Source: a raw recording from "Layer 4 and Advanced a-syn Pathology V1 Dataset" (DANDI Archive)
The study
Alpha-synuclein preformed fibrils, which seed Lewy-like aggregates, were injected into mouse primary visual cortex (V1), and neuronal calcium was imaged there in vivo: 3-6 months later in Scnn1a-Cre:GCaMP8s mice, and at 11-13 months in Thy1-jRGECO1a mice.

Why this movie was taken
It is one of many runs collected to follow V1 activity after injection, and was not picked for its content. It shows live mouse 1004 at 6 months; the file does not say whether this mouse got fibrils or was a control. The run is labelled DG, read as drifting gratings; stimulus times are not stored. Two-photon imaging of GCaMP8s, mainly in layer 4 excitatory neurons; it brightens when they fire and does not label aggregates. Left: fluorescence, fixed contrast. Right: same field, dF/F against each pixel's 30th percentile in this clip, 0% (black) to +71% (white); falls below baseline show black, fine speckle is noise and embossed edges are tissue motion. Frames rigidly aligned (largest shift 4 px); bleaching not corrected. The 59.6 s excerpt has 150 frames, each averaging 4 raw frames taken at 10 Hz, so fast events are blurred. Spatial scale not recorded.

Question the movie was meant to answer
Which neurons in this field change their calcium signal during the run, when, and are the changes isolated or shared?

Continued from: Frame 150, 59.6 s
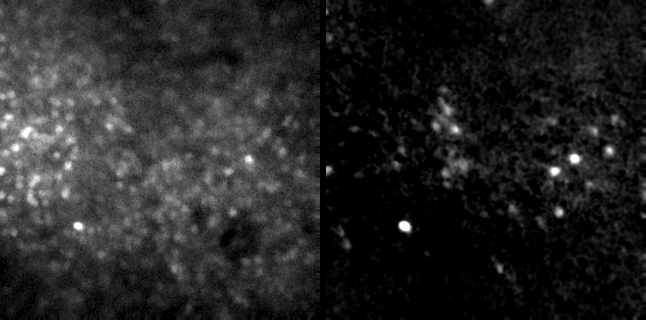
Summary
Layer 4 excitatory neurons combine thalamic and local input. Spiking admits calcium, which GCaMP8s reports before it is cleared. Here, small changing sets of neurons were active among many that showed no clear rise. Scattered somata were active at the start (0–9 s). At 10.4–11.6 s a band beyond the packed group switched on, and part of it fired again at 12.8–13.2 s with added members before winding down by about 17.6 s. A dispersed set built up in waves (20.8–22.8 and 24.8–25.6 s), strengthened together at 27.2 s and had mostly faded by 31.2 s. Sparse activity followed: a soma beside the upper vessel-like gap (about 31–42 s), a lower-field trio (36.4 s), the rim neuron (40.4–45.6 s) and a lower-field pair (around 46 s). Dispersed groups returned at 51.2 and 56.0 s. The clip ended with one strong sustained neuron and far-side somata rising together at 59.2 s. Diffuse fluorescence swung throughout, often independently of the somata.

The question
Partly answered. The movie shows that changes are both shared and isolated. The clearest shared events are at 10.4–10.8, 12.8–13.2, 22.0–22.8, 24.8–25.6, 27.2, 36.4, 51.2, 56.0 and 59.2 s; in several, somata stay bright as the background falls (11.6, 27.6, 36.4, 51.6 and 56.8 s). The upper-gap soma and the sustained soma below the packed group (57.2–59.6 s) show more individual timing. The rim neuron lies between: a few far-side cells rose weakly with it at 40.4 s, but only it stayed strong. Even co-recruited cells decay differently.

Weak responders, most packed-group flickers and the haziest rises after 58.8 s stay uncertain because movement or focus could produce them. Averaging to 0.4 s hides firing order. Without stimulus times, treatment or a control comparison, neither grating responses nor pathology effects can be judged.

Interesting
1. Neurons appear to be reused with different partners. Three somata active at 0.0 s are active again at 11.6 s, while the lowest cell and an upper soma from 11.6 s return by 26.8 s; the cell beyond the packed group's inner side joins at 13.2, 25, 45 and 56 s. They may share tuning or recurrent connections. Fairly sure of the reuse, unsure of the cause. Test: segment somata, compare co-activity with shuffled traces, and align it to grating direction.

2. Some neurons stay active far longer than GCaMP8s takes to decay, which in mouse V1 is a median half-decay of 0.14 s after a stimulus [PMC10060165]: the upper-gap soma for about 10 s, the rim neuron for about 5 s. Sustained drive, hyperexcitability or impaired calcium clearance could do this. In other fibril-injected mice, somatosensory neurons were more active and more synchronous but their calcium transients decayed normally [PMC8643497], which would favour prolonged firing. Sure of the duration, unsure of the cause. Test: targeted electrophysiology with imaging, control mice, and later staining for phosphorylated alpha-synuclein in the same cells.

3. Diffuse swings are often uncoupled from somata. Until about 55 s, frames with a diffuse signal some 17% higher show cell contrast only 3–7% higher and an equally good match to the usual cell pattern, apart from brief disturbances near 0.8 and 22.4 s. A brightness change should scale both, and a focus change should spoil the match, so fluctuating neuropil or out-of-focus cells is likelier. In other mouse V1 recordings neuropil signals fluctuate coherently over at least 200 µm, more than cells do [PMC5519560]. The last seconds are different, with a probable plane shift. Moderately sure. Test: add an activity-independent reference fluorophore, track axial motion, and record running and pupil size.

